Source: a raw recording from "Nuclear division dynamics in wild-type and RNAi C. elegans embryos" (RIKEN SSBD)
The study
A collection of 3D time-lapse DIC recordings of early C. elegans embryos, either wild type (N2) or with one gene silenced by RNAi, made to measure nuclear division dynamics.

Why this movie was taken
It is one recording of many, not chosen for what it shows, and may be uneventful. It films a single embryo after RNAi of kbp-1 (R13F6.1); the collection also holds another kbp-1 RNAi recording and wild-type recordings. Imaging is label-free DIC, so there is no fluorescent marker and brightness does not report any molecule. The six panels (three across, two down) are six focal planes of the same embryo, 3.5 µm apart, in reading order; a nucleus can pass from one panel to the next, and material between planes may be missed. Scale 0.158 µm per pixel in the 1200 by 800 frames. There are 180 frames, 40 s apart, from 0 to 119.3 min; time zero is the start of recording, and time since fertilisation is not recorded. Anterior is not marked. Each frame was shrunk and divided by its median brightness, so overall brightness changes are not meaningful. 20 frames are missing from this copy and are black. When the RNAi was applied and how strongly the gene was silenced are not stated.

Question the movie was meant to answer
When, where and how do the nuclei of this kbp-1 RNAi embryo divide, and does this differ in any way from wild type?

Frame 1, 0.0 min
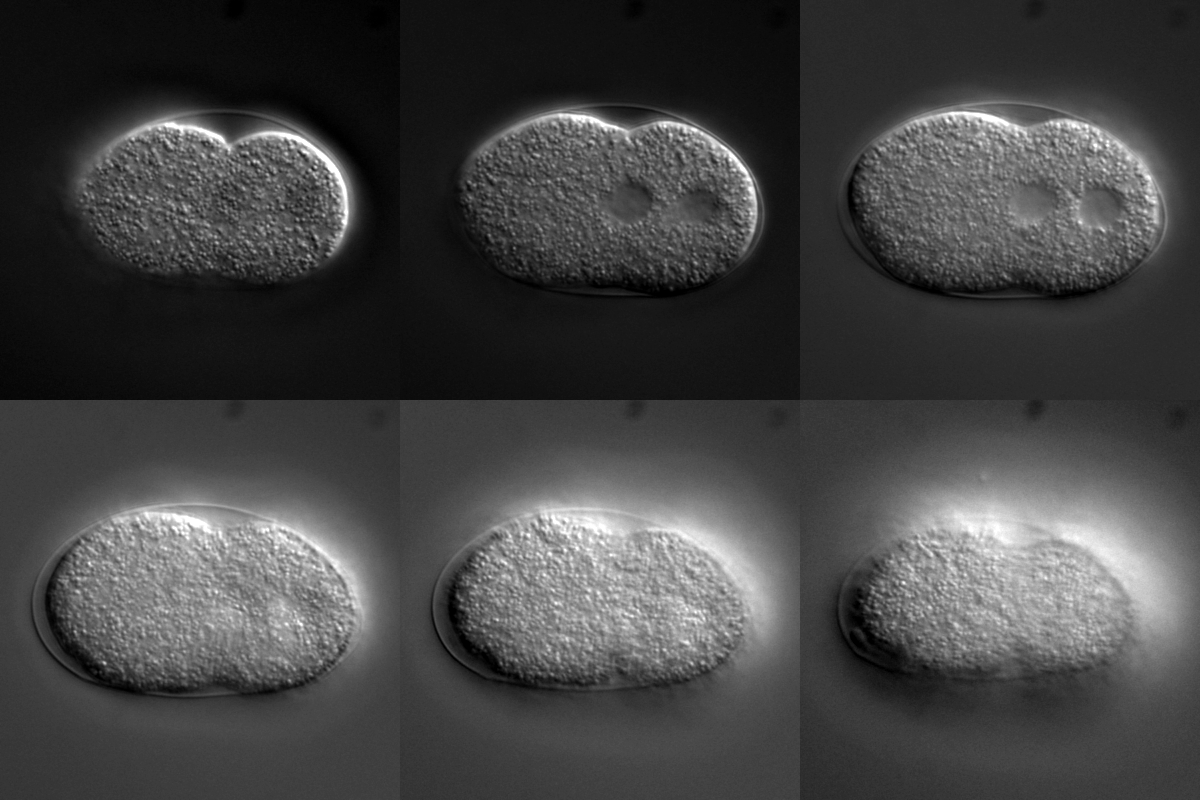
This is a one-cell C. elegans embryo inside its eggshell. Yolk and other granules fill the cytoplasm, and the nuclei show in DIC as smooth, granule-free discs. Normally the sperm's centrosomes define the posterior, and actomyosin contracts toward the anterior. The oocyte pronucleus then travels along microtubules to the sperm pronucleus; the pair centres, rotates and builds a spindle, and an unequal division gives a larger AB and a smaller P1. KBP-1 belongs, from other work, to the MIS-12 complex of the KNL-1/MIS-12/NDC-80 network, which couples the holocentric chromosomes to spindle microtubules. Its loss should therefore show mainly in spindle elongation, chromosome segregation and the shape of daughter nuclei, not in pronuclear migration.

The zygote is now in late pronuclear migration. Two pronuclei, each about 7 µm across, lie roughly 10 µm apart centre to centre in the second and third planes and have not yet met. Both sit in the same half of the embryo, so that half is probably posterior, with the outer one the sperm pronucleus. A small body in the space at the opposite end may be a polar body, which would fit. The indentation near the middle is most likely the pseudocleavage furrow, since neither a spindle nor a complete partition is visible. Up to here the embryo looks like wild type.

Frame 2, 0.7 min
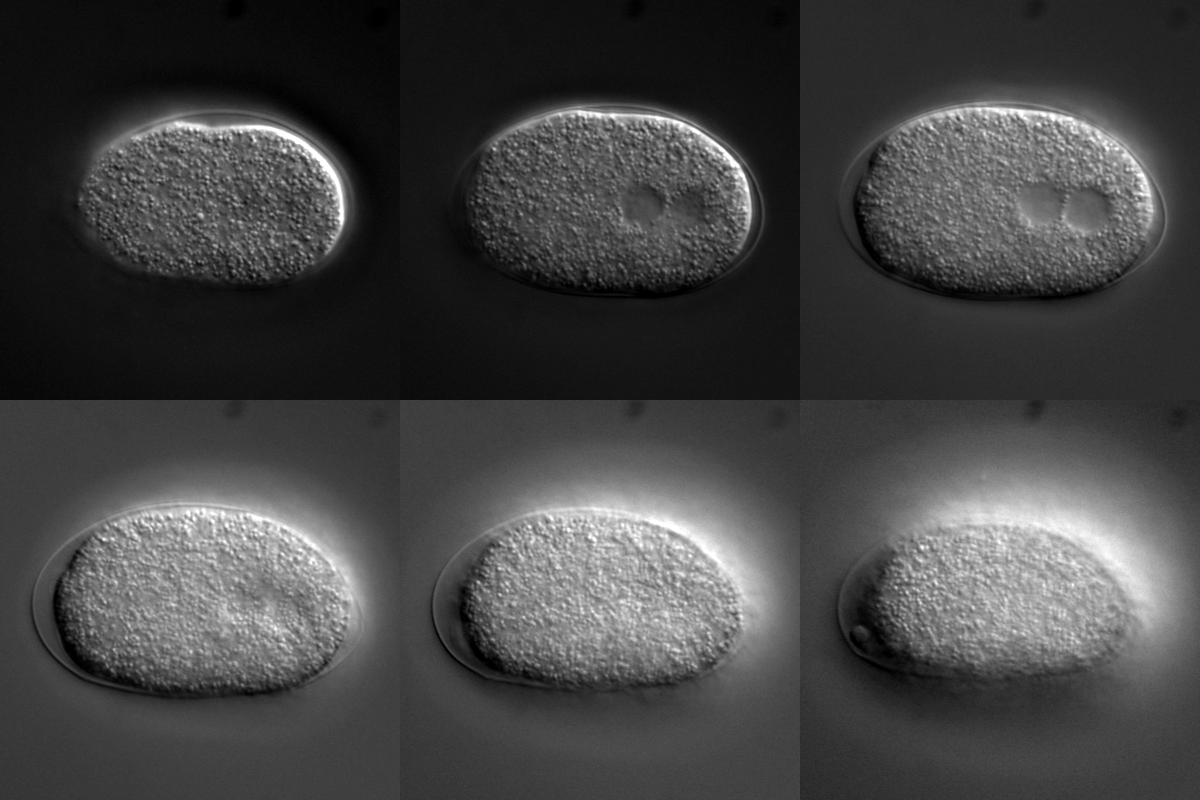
The two pronuclei have met: their centres, about 10 µm apart before, are now roughly 7 µm apart, about one diameter, with only a thin line between them in the third plane. Both moved, each by about 1.5 µm in 40 s. That fits dynein on the oocyte pronucleus pulling it along microtubules toward the sperm centrosomes, while the sperm pronucleus begins to leave the cortex. The centrosomes themselves cannot be made out. Both nuclei keep smooth, sharp outlines, so their envelopes are still intact.

At the same time the pseudocleavage furrow has almost completely relaxed, leaving a shallow dip in the first plane. This confirms that it was not cytokinesis, and probably reflects falling actomyosin tension as the polarising contraction ends. The zygote has rounded away from the eggshell at the far end, where the small round body is clearer, supporting that end as anterior. Kinetochores are not yet needed, so this normal meeting says nothing about how well kbp-1 was silenced.

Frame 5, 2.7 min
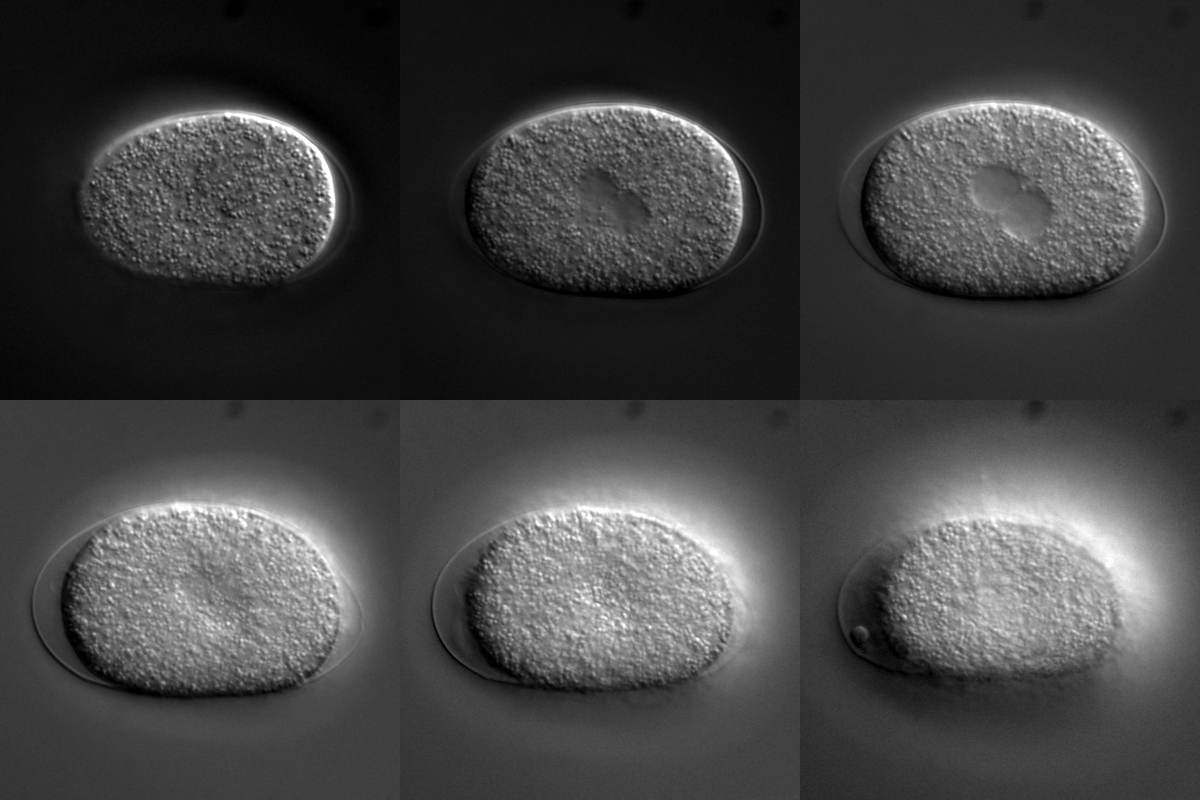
The joined pronuclei are centring and rotating together. Over two minutes their midpoint moves about 8 to 9 µm toward the anterior, to within about 1 µm of the zygote's centre. It slows as it goes, covering roughly 4, 2.5 and then 1.5 µm in successive 40 s steps. That fits pulling by dynein on the centrosomes' microtubules, which would balance out as the lengths of the two asters even up.

Meanwhile the line through the two pronuclei, at first nearly parallel to the long axis, tilts to about 40 to 45°. The centrosomes normally sit at either side of the contact line, so this turn probably carries them about halfway toward the long axis, where the spindle will form. Both envelopes still look intact.

The pseudocleavage dip has gone, and the zygote has rounded up, shortening by 2 to 3 µm and now leaving a gap at the posterior end too. This probably reflects a change in cortical tension before mitosis. The kinetochore is still untested.

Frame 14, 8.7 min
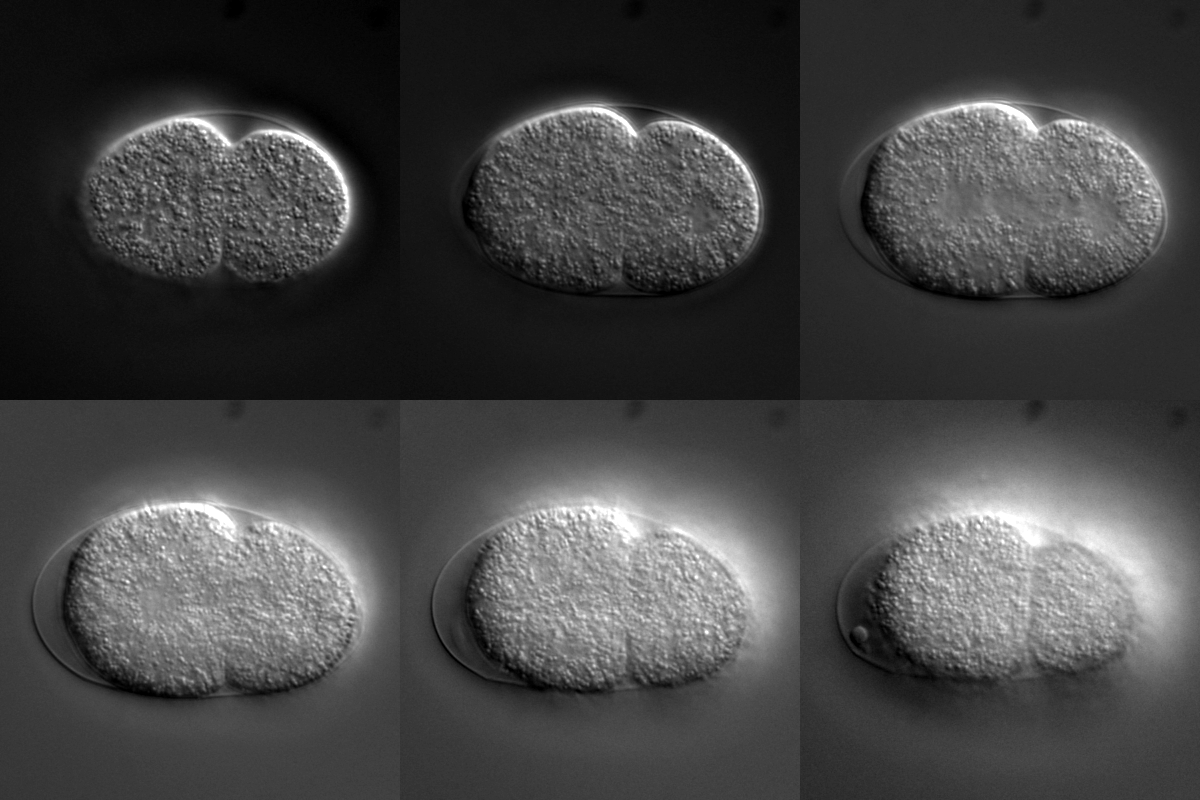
The zygote has gone through mitosis and is now in cytokinesis. By 4.0 min the pronuclei had shrunk and the line through them lay almost across the long axis, so rotation was nearly complete. By 5.3 min both discs had gone and a smooth, granule-free zone stretched along the axis, so the envelopes had broken down and a spindle had formed. At 6.7 min the granules line up in rays, a sign of large microtubule asters.

By 8.7 min the furrow divides the outer planes but the middle planes remain joined, as expected of a closing actomyosin ring. It cuts deeper from one side and sits at about 56% of the length from the anterior, giving a larger AB, so polarity and spindle displacement look normal. The dividing cell lengthens by roughly 3 µm, closing the posterior gap.

The smooth zone, spindle plus asters, stays about 20 to 22 µm long from 5.3 to 6.7 min, then stretches and tilts by 7.3 min, so anaphase probably began after 6.7 min. In C. elegans zygotes, weak kinetochore attachment lets the poles separate too early (PMC5818066). Wild-type recordings lengthen at least as early, so no premature separation is evident, though 40 s sampling of a blurred zone is a coarse test. DIC does not resolve the chromosomes.

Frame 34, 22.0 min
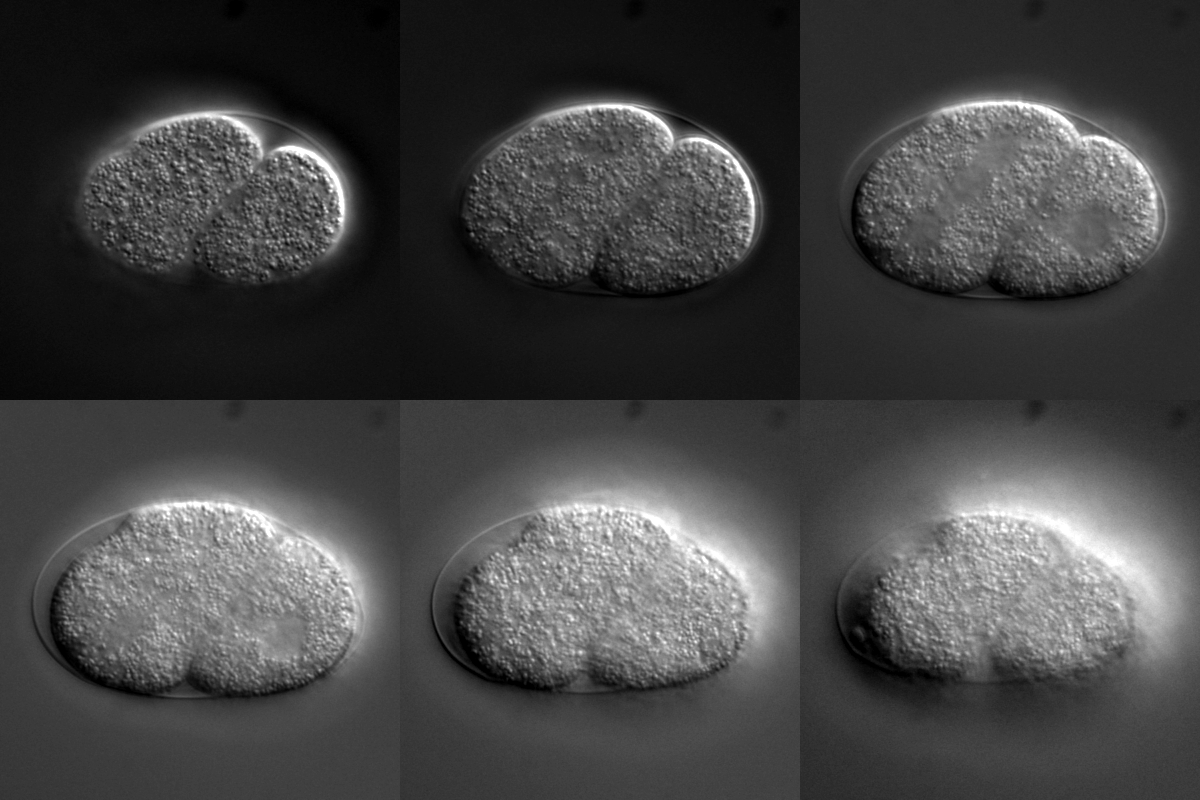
The zygote has completed its first division, and AB has entered mitosis ahead of P1. The partition is complete by 10.7 min. Each daughter then re-forms a nuclear envelope, faint at first and sharp by 13.3 min, as one rounded disc per cell. The nuclei enlarge, probably by import and chromatin decondensation. No extra nuclei stand out, so gross missegregation is not evident; lagging chromatin or micronuclei between planes could be missed. AB's nucleus forms beside the new partition and then moves to the cell centre. Wild-type recordings do the same, with newborn sister nuclei roughly 7 to 13 µm apart against about 12 µm here, so this start is normal.

AB's nucleus loses its outline by 20.0 min while P1's remains sharp; by 22.0 min P1's is fading too, suggesting imminent envelope breakdown. This lag matches wild type, where polarity speeds mitotic entry in AB. AB's spindle lies nearly across the long axis at 21.3 min, then swings oblique as it lengthens. By 22.0 min its two clear zones are about 16 µm apart, probably poles in anaphase. As AB lengthens within the eggshell, its boundary with P1 tilts, consistent with the normal skew that positions ABp over P1's lineage.

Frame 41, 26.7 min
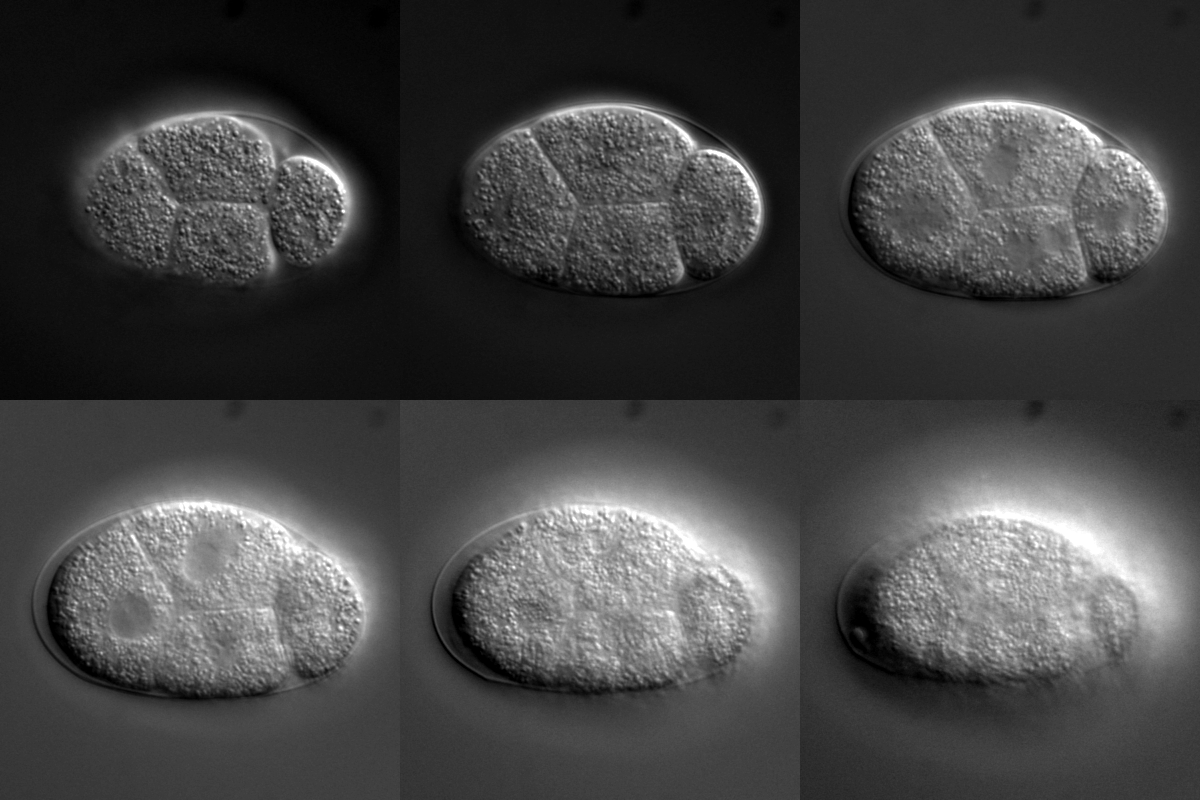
AB and then P1 have divided, bringing the embryo to the four-cell stage. AB's furrow is cutting in at 22.7 min and ABa and ABp are separated by 24.0 min. P1 is still undivided then, and EMS and P2 are clearly partitioned only at 26.0 min. This lag of roughly two to three minutes resembles the wild-type asynchrony, set by polarity-dependent cell-cycle control.

The cells pack as a rhombus: ABp touches both EMS and P2, while ABa is kept from P2. In wild type, this geometry lets P2 signal to ABp through Notch and to EMS through Wnt. The straight ABp–EMS contact probably forms as the rounded mitotic cells flatten together.

ABa and ABp have each rebuilt a nucleus, seen as a smooth disc about 7–8 µm across. EMS and P2 show only vaguer clear zones, as expected of later exit from mitosis. No clear micronucleus or chromatin bridge is visible, so there is still no obvious kinetochore defect, though DIC could miss a mild one.

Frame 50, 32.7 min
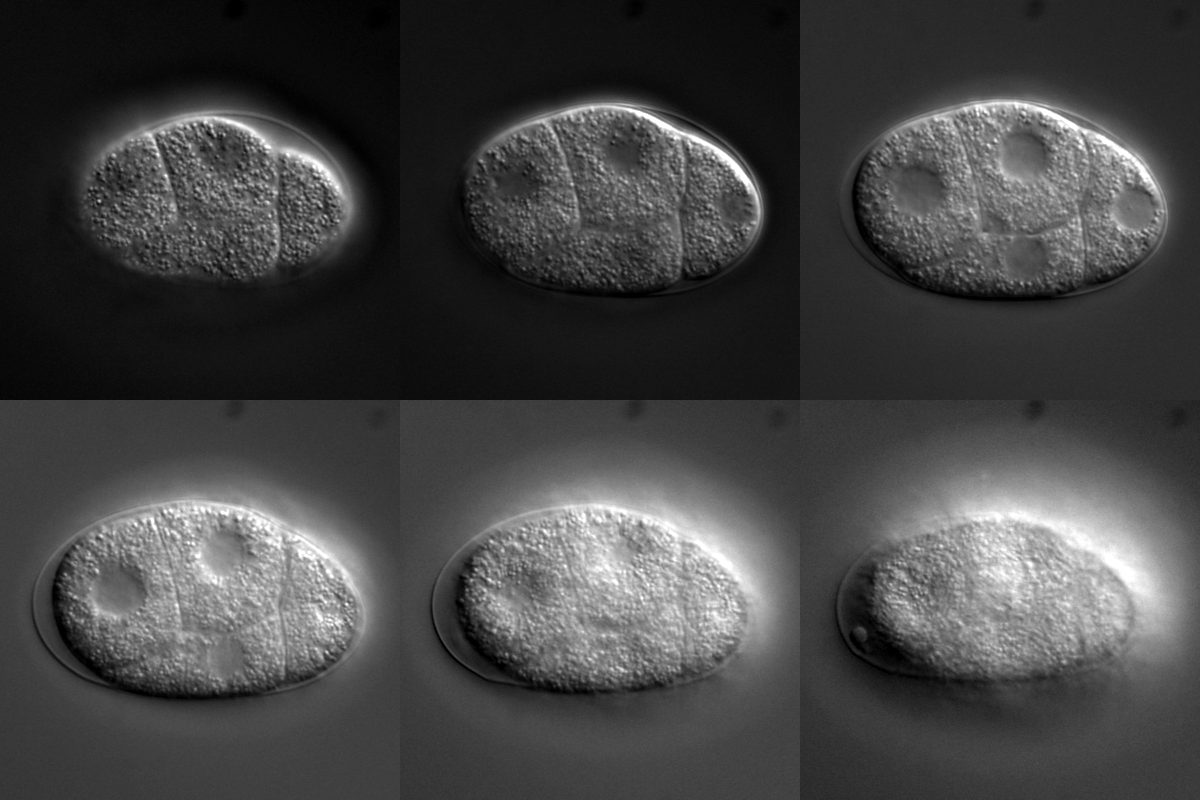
All four cells are now in interphase, each with one rebuilt, smooth-edged nucleus. EMS and P2, whose nuclei were only vague zones before, show recognisable discs by 28.0 to 28.7 min, lagging the AB daughters as expected from their later division. ABa's nucleus grows from about 7 to nearly 9 µm, probably by import and chromatin decondensation; those of EMS and P2 stay smaller. No extra or clearly fragmented nucleus appears, so KBP-1 function was probably sufficient through two rounds of mitosis, or the silencing was weak. Mild aneuploidy would be invisible in DIC.

The cells also change how they press together. ABp's once-straight contact with EMS bows into EMS from about 30.7 min, suggesting ABp has higher pressure or EMS a softer cortex. EMS's nucleus moves 3 to 4 µm ventrally, over half of it before the bowing, and stays about 4 µm from the contact throughout. So it travels with the contact, and early on this is probably ordinary recentring after telophase. By 32.7 min P2 has flattened against its neighbours and the outer cleft beside ABp has nearly closed, probably as mitotic rounding relaxes and adhesion spreads the contacts.

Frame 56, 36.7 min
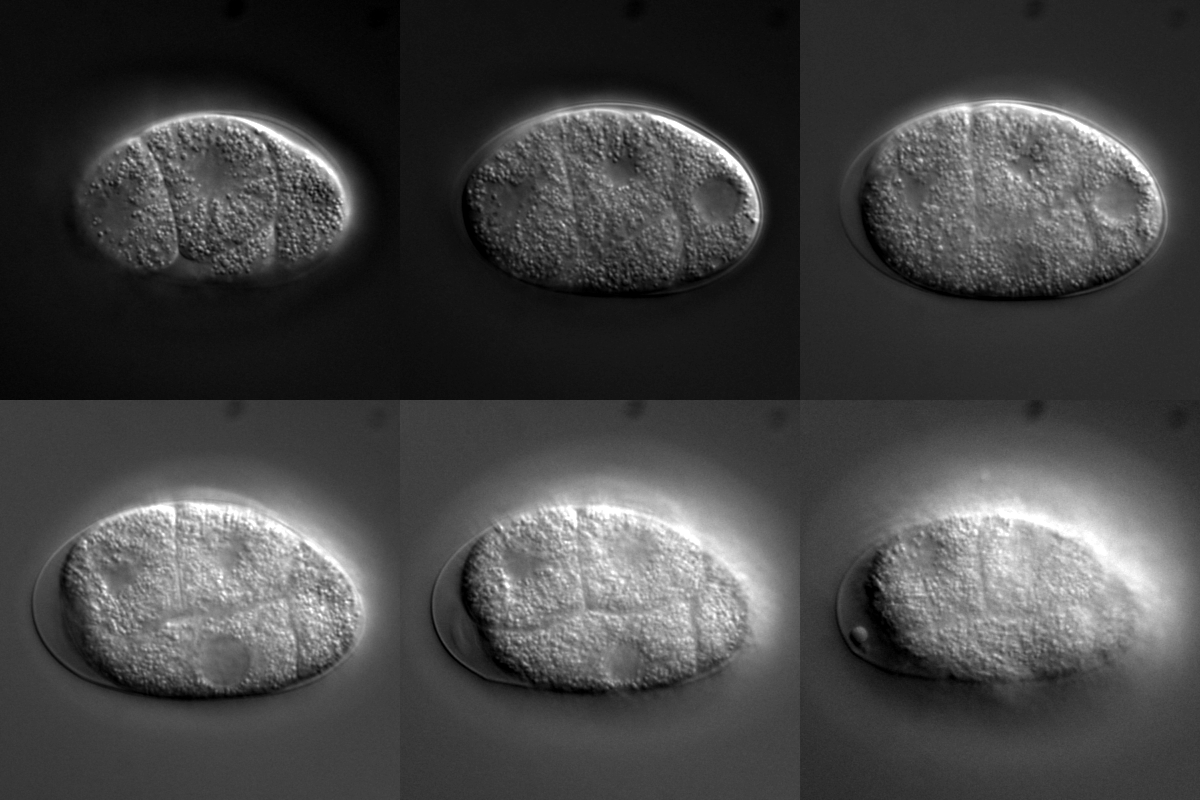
ABa and ABp have entered their next mitosis together, ahead of EMS and P2. Their nuclei shrink and fade from about 34.7 min, and by 36.7 min only irregular clear patches remain, so both envelopes have probably broken down. EMS and P2 keep smooth nuclei about 7–8 µm across, the lineage timing expected of wild type. In both AB daughters, clear zones now lie in shallow and deep planes, with granules raying out in ABp's shallowest plane. These are probably spindle poles and asters, with the spindles tilted steeply along the viewing direction, so chromosome separation will be hard to judge. No furrow is visible.

The cells have also rearranged around the long axis. ABp expands over the shallow side while EMS sinks, its nucleus passing from the third and fourth planes to the fourth and fifth, mostly after 36.0 min. P2's nucleus shifts slightly shallower instead, so this is not simply refocusing. Rolling within the eggshell, or mitotic AB cells pushing EMS aside, could explain it.

